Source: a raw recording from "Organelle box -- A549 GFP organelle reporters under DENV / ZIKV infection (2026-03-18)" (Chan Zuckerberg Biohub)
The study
Live A549 human lung adenocarcinoma cells, each well carrying one GFP-tagged organelle marker, were imaged in 3D on a spinning-disk confocal under four conditions: two uninfected replicate wells, Dengue virus and Zika virus. The collection allows organelles to be compared with and without infection.

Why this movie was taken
It is one field of an uninfected control well (B2), one of 16 uninfected fields with this marker (wells A2 and B2). Left panel: GFP-tagged TOMM70, marking the mitochondrial outer membrane, as a maximum projection that may not span the cells' whole depth. Right panel: label-free phase of the same field, one plane. There is no nuclear or infection marker. Four frames only, at 0, 6, 12 and 18 h after the first frame; cells can move, divide or detach unseen between them. 0.353 µm per pixel. Fluorescence is reduced in size and shown at fixed contrast with gamma 0.7; the brightest parts can saturate. Bleaching, drift and focus are not corrected. Nobody chose this field for what it shows, so it may be uneventful.

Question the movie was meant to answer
Without virus, what do the mitochondrial network and the cells' shape, number and arrangement look like over 18 h, as a baseline for the infected wells?

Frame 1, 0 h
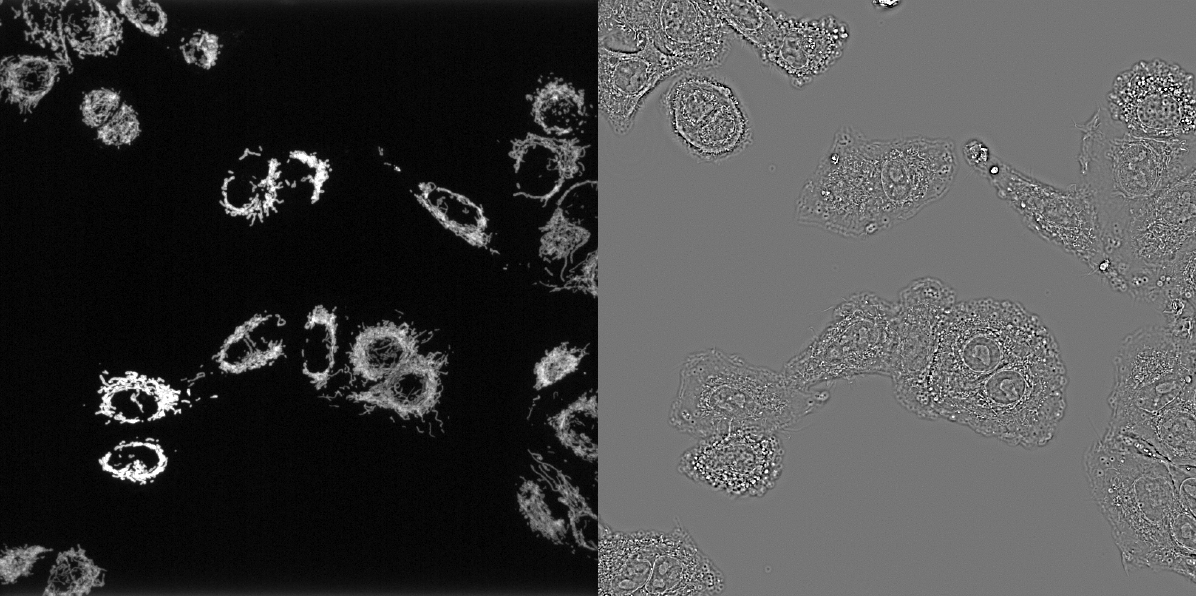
These A549 lung adenocarcinoma cells carry GFP on TOMM70, an outer-membrane receptor that takes chaperone-delivered precursor proteins, including metabolite carriers, into the import pathway. The marker therefore outlines mitochondria; it does not report their membrane potential or ATP output. Fusion, fission and transport along microtubules continually reshape this network. In other work, dengue impairs mitochondrial fusion by cleaving mitofusins (PMC4696832), Zika fragments mitochondria in neural cells (PMC7785723), and TOMM70 relays MAVS antiviral signalling (PMC7583919), so this well shows how much mitochondria and cells vary without virus.

The culture is subconfluent, with flattened cells in small epithelial islands separated by bare substrate that leaves room to spread, migrate and divide. Most networks are dense around the nucleus, whose volume appears as a dark hole, and send thin tubules outward, most clearly in the adjoining central pair, which may be sisters or one binucleate cell. A few cells have far brighter, shorter, thicker-looking mitochondria. They probably express more tagged TOMM70, which could itself promote clumping, although saturation also thickens tubules. Network form already differs between uninfected neighbours.

At upper left, a tall, compact doublet is already two units: two separate tubular networks, each wrapped around its own nucleus-sized hollow, meet at the bar seen in phase. That bar is therefore probably a cell boundary, not a metaphase plate, and whether the two are recent daughters cannot be told. Other compact cells, including the lower of the two brightest and one at upper right, are packed or rimmed with granules.

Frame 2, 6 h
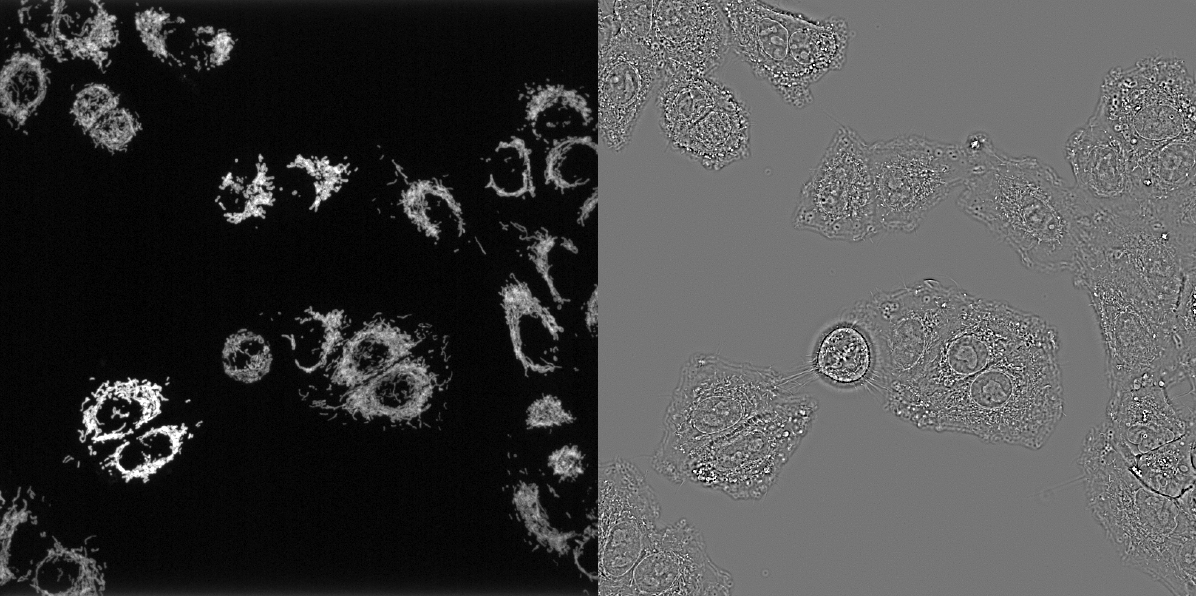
The uninfected cells are proliferating and spreading. The bridging cell left of the central pair, flat at 0 h, has probably entered mitosis: it is now a smooth, phase-bright sphere still tethered by thin retraction fibres, and its mitochondria have drawn into a compact ball. In other mitotic cells, cortical tension drives rounding and CDK1-driven DRP1 activity promotes fission (PMC10378656), but no chromosome marker confirms the stage here.

The compact doublet at upper left has hardly changed: the same two networks meet at the same boundary, so it was two units throughout and gives no evidence of a division in this interval. In the central pair, a mitochondria-free strip now runs along the dark line that already separated the nuclei in phase at 0 h. This favours two cells, but no boundary can be followed out to the free edge, so one binucleate cell is not excluded.

The lower bright cell, compact and granular at 0 h, has flattened against its neighbour, and the granule-filled cell at upper right has spread too, so the compact form is temporary in both. The two bright cells keep short, thick-looking mitochondria, suggesting stable expression differences. Elsewhere, the elongated cell at upper right has broadened and its mitochondria now form a horseshoe around the nucleus, showing how network layout follows cell shape without virus.

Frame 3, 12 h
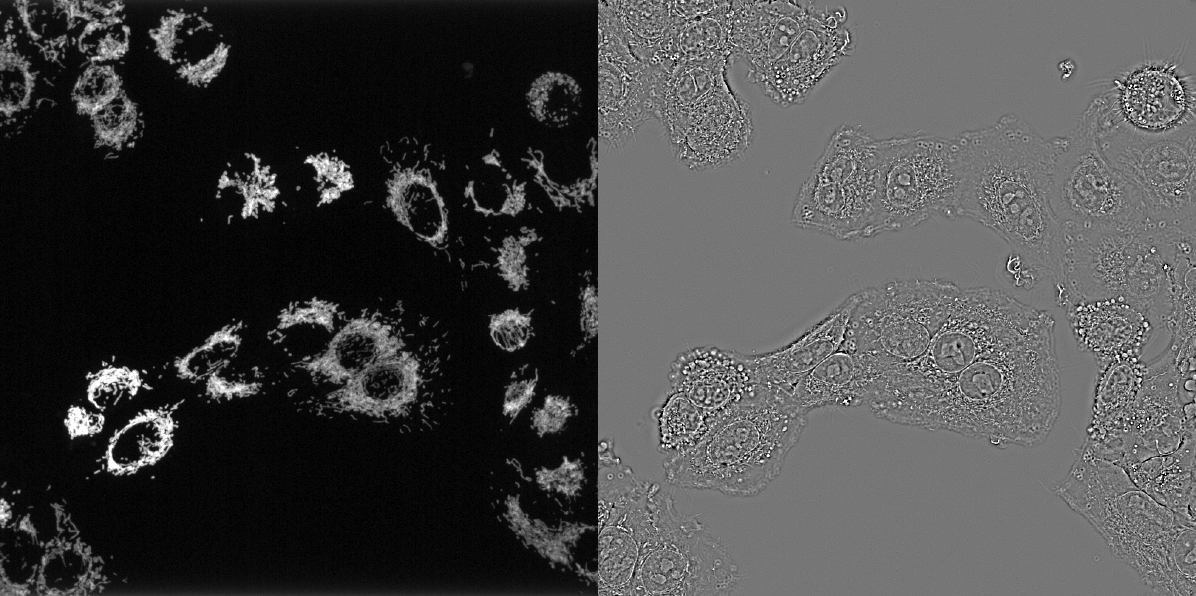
The uninfected cells keep dividing, and their daughters rebuild spread mitochondrial networks within hours. The mitotic sphere beside the central pair has been replaced by two flattened daughters, which bridge the gap to the bright pair. Each has tubules curved around its nucleus, so the compact mitotic arrangement was temporary and re-spreading took less than 6 h.

The upper cell of the bright pair has probably divided too, unseen between frames: two compact, granular cells now sit in its place, beside its still-flat neighbour. Both remain very bright, as expected if daughters inherit tagged mitochondria and keep the expression level of their mother. On the right, where one spread cell had a horseshoe network, two adjoining compact cells rimmed with phase-bright bodies now sit, probably another pair of daughters.

At upper right, the cell that was compact and granular at 0 h and spread at 6 h has rounded, with radial retraction fibres and short, scattered mitochondria pushed around a clear zone, probably in mitosis. If so, it was unlikely to be newborn at 0 h, so granular compaction is not unique to new daughters. The central pair's strip has closed, leaving its cell number uncertain. In the bright upper-middle pair, mitochondria have gathered into denser clumps beside the nuclei, so clustering alone cannot indicate infection; its left cell shows two touching nuclear outlines and may be binucleate or have a lobed nucleus.

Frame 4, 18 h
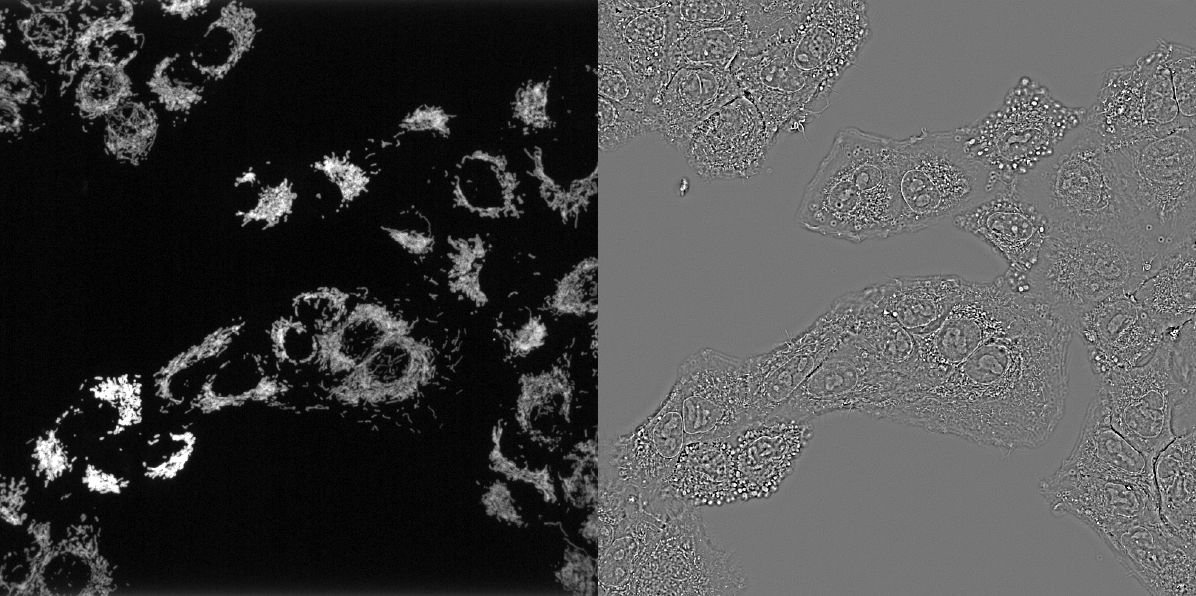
Proliferation and spreading are filling the bare substrate, and cells now cover about 60% of the field against about 43% at 0 h. The flat lower cell of the bright group has probably divided unseen: two compact cells with vesicles at their margins replace it, their mitochondria in separate crescents of short rods. The two daughters that looked like this at 12 h have flattened, giving four bright cells where there were two at 0 h, which supports inherited expression. Compaction thus often follows division and passes, but a granular rim alone does not prove it: an upper-left cell has kept its granules since 0 h.

Right of the clumped upper-middle pair, a spread cell with a ring-like network is likewise replaced by two separated, vesicle-rimmed cells, probably its daughters. Beside the central pair, one mitochondrial arc has become two rings around nuclei, suggesting another division. Where the rounded cell stood at upper right, two nuclei now face each other across a sharp boundary, probably its daughters, although one is cut off by the field edge.

The upper-middle pair stays clumped, its left cell still with two nuclear outlines. In the central pair, more short mitochondria lie detached beyond the dense perinuclear network than at 0 h, as its lamella spreads. Without virus, then, short, scattered, clumped or one-sided mitochondria can reflect recent division, spreading or cell-to-cell variation; infected wells should be compared with that range.

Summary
These A549 cells grow as flat epithelial islands, and their TOMM70-labelled mitochondria are reorganised as cells spread, round up and divide. At 0 h, networks surround the nuclei; a compact doublet at upper left is already two units and remains two throughout. At 6 h the bridging cell left of the central pair is a mitotic-looking sphere with balled mitochondria. By 12 h two flattened daughters with perinuclear networks replace it. The two brightest cells become three by 12 h and four by 18 h, passing through a compact, granular form that then flattens in the first pair of daughters. A spread cell on the right is replaced by two between 6 and 12 h, and between 12 and 18 h the same happens beside the upper-middle pair and beside the central pair. The rounded cell at upper right (12 h) probably becomes two by 18 h. Because most divisions fell between frames, "post-division" is an inference for many compact cells. TOMM70 marks mitochondrial layout here, not function.

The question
Partly answered. Without virus, mitochondria range from dense perinuclear networks with outlying tubules (central pair, all frames) to horseshoes (6 h), mitotic balls or scattered fragments (6 and 12 h) and one-sided or clumped masses (12 and 18 h). The central pair gains short, detached peripheral mitochondria as it spreads, so these too occur without virus. Cells lie flat in islands, with temporary rounding. The lower central group grows from six nuclei at 0 h to about ten at 18 h, and cell cover rises from about 43% to 60% of the field. I see no clear death or general network collapse. Six-hour gaps hide fission, fusion and most divisions, edge cells cannot be tracked reliably, and one field cannot give the normal range or show what infection changes.

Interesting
1. Several probable newborn pairs carry round, phase-bright bodies at their margins (12 and 18 h), and the bright pair seen at 12 h has largely flattened by 18 h. But the granular cell at upper right at 0 h had rounded, probably for mitosis, only 12 h later, and an upper-left cell stays granular throughout, so the link to division is partial. The bodies could be blebs, endocytic vesicles or lipid stores; their identity is unknown. Test with H2B, membrane and lipid-droplet labels at 5-minute intervals.

2. The brightest cells and their probable daughters keep short, thick-looking mitochondria, whereas the upper-middle pair clumps at lower brightness. Expression may influence form but is probably not the whole explanation. Confidence is low because about a fifth of the mitochondrial area in the brightest cells is saturated. Sort cells by GFP level and compare with an independent mitochondrial dye, or with endogenously tagged TOMM70, at lower exposure.

3. The central pair does not visibly divide over 18 h while neighbours do, but this need not mean arrest: untreated A549 cultures double in about 24 h (PMC7781920), and the upper-middle pair shows no division either. It may be two cells or one binucleate cell, since the strip between its networks is clear only at 6 h; the left upper-middle cell also looks binucleate or lobed. Test with membrane and nuclear labels, then FUCCI and tracking for at least two cycles.

